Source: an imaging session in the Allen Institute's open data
# The apical trunks of layer 5 neurons are busiest a second after a pattern appears

When a slowly drifting pattern appears before a mouse, layer 5 neurons in its visual cortex respond within half a second. In the mouse described here, their apical dendrites took only a modest part in that first response. They became twice as active about a second later, although the pattern had not changed. The dendrites did not lag behind their cell bodies, but joined them more often as the stimulus went on. This is visible because the recording cuts through the same neurons at several heights, so that a cell body and its own dendrite can be watched together.

Two other things stand out. Raising the pattern's contrast quietened about a fifth of these neurons while exciting another fifth. And for its first second, a brief fidget roused them as much as the start of a run.

## The cells and the experiment

Layer 5 pyramidal neurons carry much of the output of the cortex. Each sends a thick apical trunk toward the brain's surface, where its branches receive feedback from other areas. Input near the cell body and input to these branches can combine to produce a dendritic calcium spike and a burst of firing. In slices of mouse visual cortex, the dendrite also ignites when the cell body fires faster than about 90 spikes per second (Shai and colleagues, 2015, PLoS Computational Biology). Calcium in the trunk therefore says something about how a neuron is firing, beyond whether it is firing. In the lower trunk, seen here, much of it probably comes from ordinary spikes spreading back from the cell body.

A five-month-old male mouse carried the calcium indicator GCaMP6f in layer 5 neurons of the Rbp4 line. Eight planes in primary visual cortex, each 400 µm wide and at nominal depths of 155 to 330 µm, were imaged about 9.5 times a second for 63 minutes. These depths are shallow for layer 5, so the layer is identified by the mouse line and the cells' shape. The head-fixed mouse had no task and was free to run on a wheel. It saw 1,090 drifting gratings in eight directions, each lasting two seconds and followed by one second of grey. Two blocks varied contrast from 5 to 80%, and two varied drift rate from 1 to 15 Hz. There were also 30 blank trials and six minutes of grey screen at the midpoint.

An "event" below is an abrupt rise in calcium well clear of the noise. Events probably reflect bursts, and most single spikes will have been missed. The median active cell body produced only 0.6 events per minute. All measurements come from this one session, and other work is named where it is used.

## One neuron appears at many depths

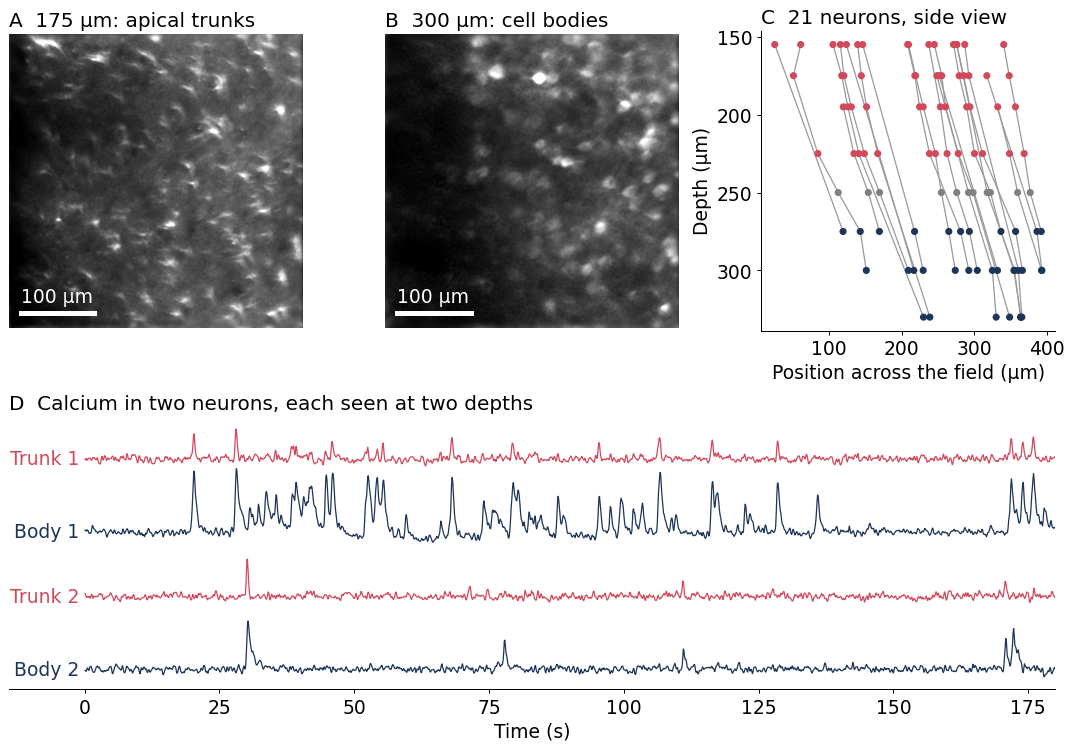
The upper four planes contain small streaks and the lower three contain round cell bodies (A, B). The streaks are evidently apical trunks in cross-section. Their activity gives this away: of roughly 25,000 possible pairings between an upper and a lower profile, just 107 shared substantial rapid fluctuations. Of those, 97 lay along a common slant about 30 degrees from vertical. None lay directly above one another or along the opposite slant, which argues against simple cross-talk between planes. The slant could come from tilted cortex or from a sideways offset between planes, so the stated depths are only approximate.

Twenty-one neurons could be followed by their shared activity from cell body to trunk (C; grey dots lie in the transitional plane), typically through five planes and over about 150 µm. Together they account for 103 of the 373 profiles in the recording. Once repeated sightings are merged, the population comprises 100 active cell bodies and 48 active trunks, some of which may be small bundles.

The two parts of a neuron flash together (D). In shared events their calcium rose within a fraction of an imaging frame of each other. It then fell to half in 0.23 seconds in the trunk and 0.37 seconds in the cell body, and the trunk was faster in 20 of the 21 neurons. It is therefore no mere blurred image of the cell body. A thin process has more membrane for its volume, which probably lets it clear calcium sooner. In 16 of the 21, trunk and cell body preferred the same orientation.

## Trunks are most active in the grating's second second

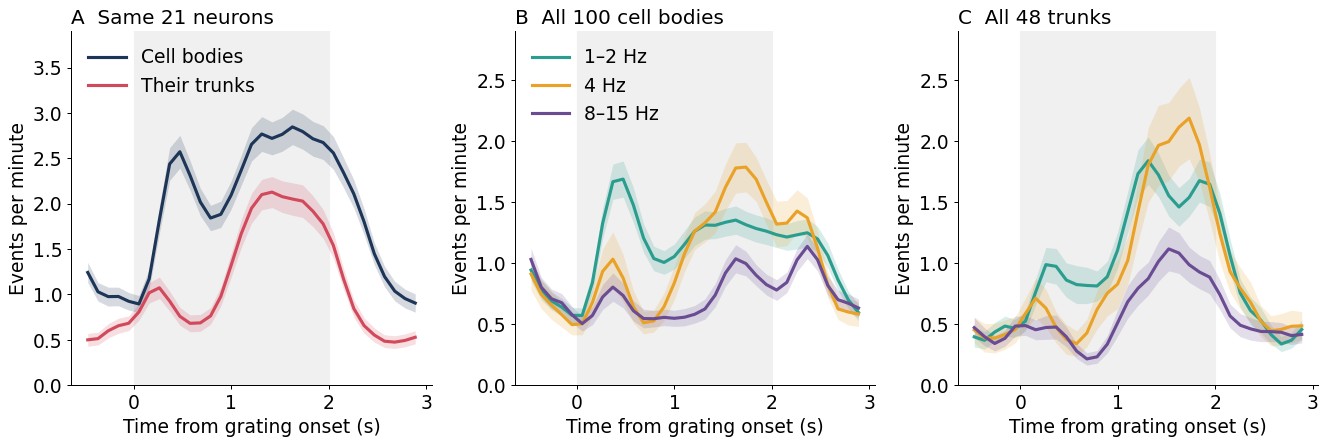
Cell bodies answered high-contrast gratings in two waves, one peaking at about 0.4 seconds and a broader one after a second (A; grey marks the grating, bands show standard errors). Their trunks showed a prompt but small onset response, fell back, and then climbed steeply at about one second.

Across all 48 trunks, the event rate was 0.47 per minute just before an 80% grating, 0.70 in its first second and 1.53 in its second. That is a 2.2-fold increase during the stimulus (95% interval 1.9 to 2.6), and 42 of the 48 trunks went in this direction. The 100 cell bodies increased only 1.3-fold. Within the 21 linked neurons, trunks increased 2.3-fold and their own cell bodies 1.4-fold. That gap is clear in the pooled events but not universal: the trunk's increase was the larger in only 12 of the 21 (p = 0.07). The cell bodies' largest events, matched in number to the trunks', increased 1.6-fold, so part of the gap arises because trunks favour large events.

Running does not create the late wave. With the mouse at rest, trunks went from 0.44 events per minute before the grating to 0.46 in the first second and 1.12 in the second. The rise was equally large with or without removing the surrounding tissue's glow, and it appeared in both halves of the session. It began at roughly the same time for slow and fast gratings (C), so it does not follow the cycles of the pattern.

Nor does it look like mere anticipation of the regular three-second rhythm. The few blank trials produced almost no rise, from 0.46 to 0.52, and the 217 gratings of 5–10% contrast only a 1.2-fold one. And the late wave was tuned, with 2.7 events per minute at a trunk's preferred orientation and 1.2 at right angles to it.

Responses that grow during a ten-second grating are known in layer 2/3, where the balance between two classes of inhibitory neuron decides whether a cell fades or builds (Heintz and colleagues, 2022, Nature Communications). My guess is that stimulus onset here recruits inhibition of the dendrite, which then relaxes. Slowly building feedback to the apical branches would fit equally well. Neither input was recorded.

## The trunk shares large events, and late ones

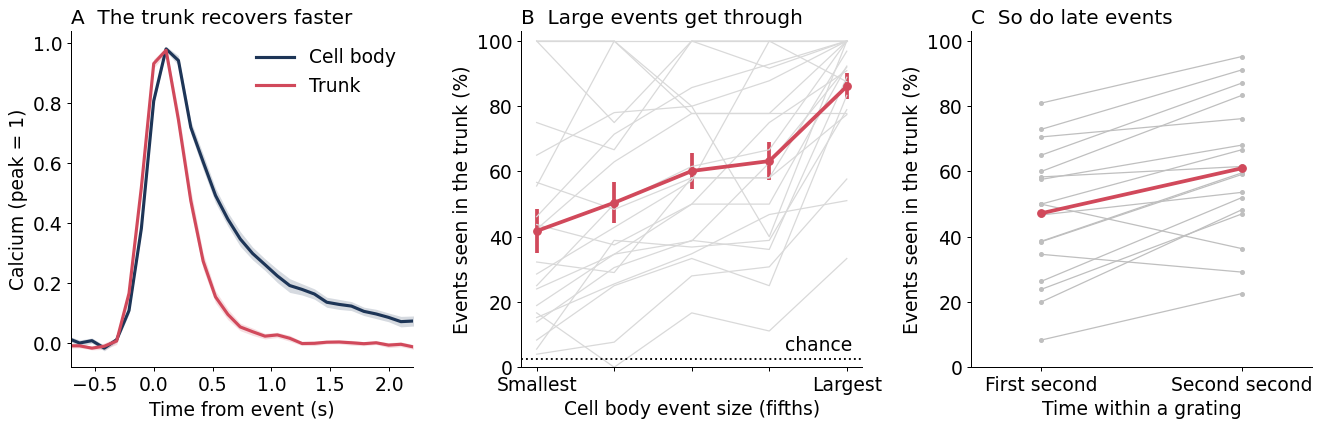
Trunk signals are brief (A), and they accompany only some of the cell body's events. In the average linked neuron, 61% of cell body events had a partner in the trunk, against 3% by chance. Weakly coupled neurons would not have been linked, so this may overstate the typical share. The share rose from 42% for the smallest fifth of events to 86% for the largest (B; grey lines are single neurons). This is what a dendrite that needs a strong burst would do, although a noisy signal would also hide small events.

The reverse link was tighter. In the median neuron, 88% of trunk events had a partner in the cell body. The exceptions are poor evidence of independent dendritic activity. Of 337 lone trunk events examined, 51% coincided with an event in a neighbouring cell on the same slanted line, against 10% for distant cells. Many probably came from another dendrite in the same bundle.

Timing mattered as well as size. The trunk joined 47% of cell body events in the first second of a grating and 61% in the second (C). Fifteen of the 17 neurons with enough events showed this increase (p = 0.0004). Late events were somewhat larger, but 10 of the 14 percentage points remained after allowing for size. That remainder was less convincing at rest (7 points, p = 0.09) and in the first half of the session alone (3 points, p = 0.24). The late wave itself is thus firmer than the claim that coupling changes.

Francioni and colleagues (2019, eLife) found similarly strong, lopsided coupling in layer 5 and reported that neither gratings nor running altered it. The raw shares here agree, for example 62% during running and 64% otherwise. For events of equal size, however, the trunk joined 13 points more often during gratings than during the long grey period, in all 14 neurons that could be compared. It joined about 5 points less often during running, a borderline difference. These exploratory results suggest that context modestly adjusts how readily the dendrite follows. They cannot show whether an event began in the dendrite or in the cell body.

## Faster drift weakens the early wave first

The two waves in the cell bodies depend differently on drift rate (panel B of the timing figure). A 1 Hz grating raised their rate from about 0.7 events per minute to 1.40 in the first second and 1.35 in the second. A 4 Hz grating produced only a brief onset peak and a dip, leaving the first-second average at 0.70. Yet its late response, 1.56, was as large as that to slower gratings. Judged on its first second, this population is nearly indifferent to 4 Hz. Judged on the next, it responds fully.

At 8 and 15 Hz both waves were weak. Twenty-eight cell bodies reliably preferred 1–2 Hz to 8–15 Hz, and five preferred the reverse. In the resting mouse, fast gratings lowered the event rate from 0.73 to 0.31 per minute in the first second. Blank trials gave 0.50, so some of that fall may be the fading of the previous response. But the surrounding mesh of fine processes also dimmed at 15 Hz, whereas it brightened at 1 Hz.

A plausible mechanism is that inhibition follows fast drift better than excitation does. At 4 Hz the two would cancel at first, until inhibition weakened. The same weakening could release the trunks, but that link is conjecture.

## Strong gratings excite some neurons and quieten others

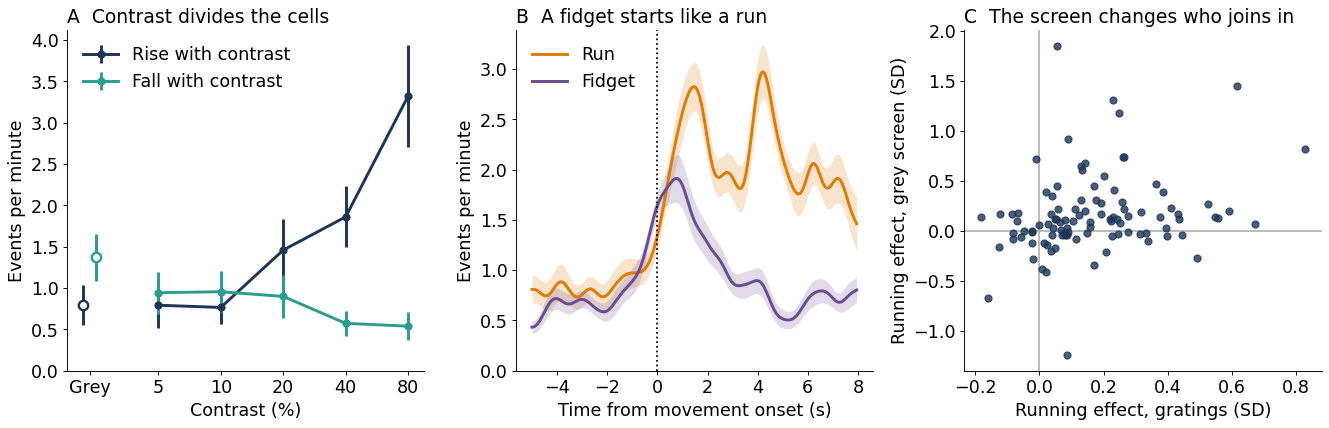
Of the 100 cell bodies, 21 had reliably more calcium at 40–80% contrast than at 5–10%. Another 21 had reliably less. The split held in the resting mouse, with 20 rising and 26 falling. The falls were subtler than the rises. Counting only clear events, 15 cells reliably rose and three fell, and the whole population climbed from 0.9 to 1.5 events per minute between 5 and 80% contrast.

Both patterns lasted. Panel A shows cells chosen in one contrast block and measured in the other, about half an hour apart. From 5 to 80% contrast, the rising group climbed from 0.8 to 3.3 events per minute, while the falling group went from 0.9 to 0.5. Raising contrast thus changes which neurons are active as well as how active they are.

The falling cells were mostly suppressed by strong gratings rather than driven by faint ones. Their average calcium during faint gratings matched that on blank trials, and it dropped below this level during strong gratings (p = 0.0004). In the long grey period they produced 1.4 events per minute (A, open circles), more than at any contrast. As a group they sprang back when an 80% grating ended, roughly tripling their rate. Still, faint gratings drew more clear events from them than the few blank trials did, and five of the 21 distinguished the directions of faint gratings, so at least some do see them.

Millman and colleagues (2020, eLife), using the same mouse line and similar gratings, found almost exclusively high-contrast preference among responsive layer 5 cells, and little suppression. Of the 56 cells here that passed a similar test of responsiveness, 30 did best at 40–80% contrast and 16 at 5–10%, so the disagreement is only partial. They imaged at 375 µm, and this session probably samples the layer's upper edge. There is a hint that depth matters. Eleven of the 21 falling cells were seen best in the shallowest cell body plane, compared with four of the rising cells (p = 0.03 for the depth difference). The same study found that somatostatin-expressing inhibitory neurons prefer high contrast, which makes them a candidate source of the suppression.

## For one second, a fidget rouses the layer as much as a run

The mouse moved faster than 2 cm per second for 15% of the session. Cell bodies then produced 2.0 events per minute, against 0.73 at rest. Movement reliably increased activity in 69 of the 100 and reduced it in four. Inactive profiles did not brighten on average, which argues against brain motion as the cause.

The initial response hardly depended on how far the mouse would go (B). Twenty-seven runs covered a median of 80 cm in eight seconds, and 44 fidgets only 4 cm. Both raised the rate from about 0.7 to 1.9 events per minute in the first second. They parted in the next, with 2.8 for runs and 1.5 for fidgets. Activity returned to baseline about four seconds after a fidget began and stayed high during a run. Across all starts, it was already about a third above baseline in the second before the wheel first stirred, a borderline effect (p = 0.05). The shared onset looks more like a change in arousal, or preparation to move, than a report of speed. No pupil measurements were available to separate those possibilities.

Which neurons joined in depended on the screen (C). A cell's running effect in a six-minute stretch of gratings predicted its effect in the remaining gratings well, with correlations of 0.6 to 0.8. The correlation between gratings and the grey period was only 0.25. Slow drift is an unlikely explanation, since the grating blocks on either side of the grey period agreed with each other (0.76). The grey period held only 96 seconds of running, however. Movement probably amplifies whatever input a neuron is already receiving, and that input changes with the scene.

## Rare events, stable tuning and no local map

Seventy-seven of the 100 cell bodies were tuned to the grating's angle, and most responded to opposite directions along one axis. Up–down motion was the commonest preference, in about a third of them, but that excess could be chance. The median tuned cell produced a clear event on only 9% of suitable gratings in its preferred direction. Even so, the population's full calcium signal, including smaller fluctuations, identified which of four orientations was shown on 99.7% of held-out trials with at least 20% contrast and drift up to 4 Hz. It identified which of eight directions on 75%.

Neighbours were no more alike than distant cells. Beyond 30 µm, tuning similarity did not change with distance. With movement set aside, trial-to-trial fluctuations were correlated at 0.025 for cells 30–60 µm apart and 0.024 for cells more than 200 µm apart. This fits the intermingled organisation usual in mouse visual cortex, with a weak influence shared across the whole patch.

There was little sign of fatigue in the cell bodies. A preferred orientation evoked 3.3 events per minute when it repeated the previous grating's orientation and 3.2 when it did not. Tuning in the two halves of the session had a median correlation of 0.84. Resting responses to an identical grating rose from 0.9 to 1.2 events per minute between halves. The cells also brightened by about half relative to their surroundings, so that increase may be optical.

## What this suggests about layer 5

These neurons kept their orientation preferences for an hour, while their manner of responding changed within two seconds. Early in a stimulus, about half of a cell body's events came without a detectable dendritic signal. Later, events were somewhat larger and the trunk took part more often. If trunk calcium marks bursts, the targets of layer 5 may receive a prompt report that a pattern has appeared, followed by a stronger one if it persists. That interpretation rests on one mouse and on calcium alone. It predicts that brief stimuli will engage these dendrites less than sustained ones. If dendritic inhibition is the cause, removing it should bring the late wave forward.

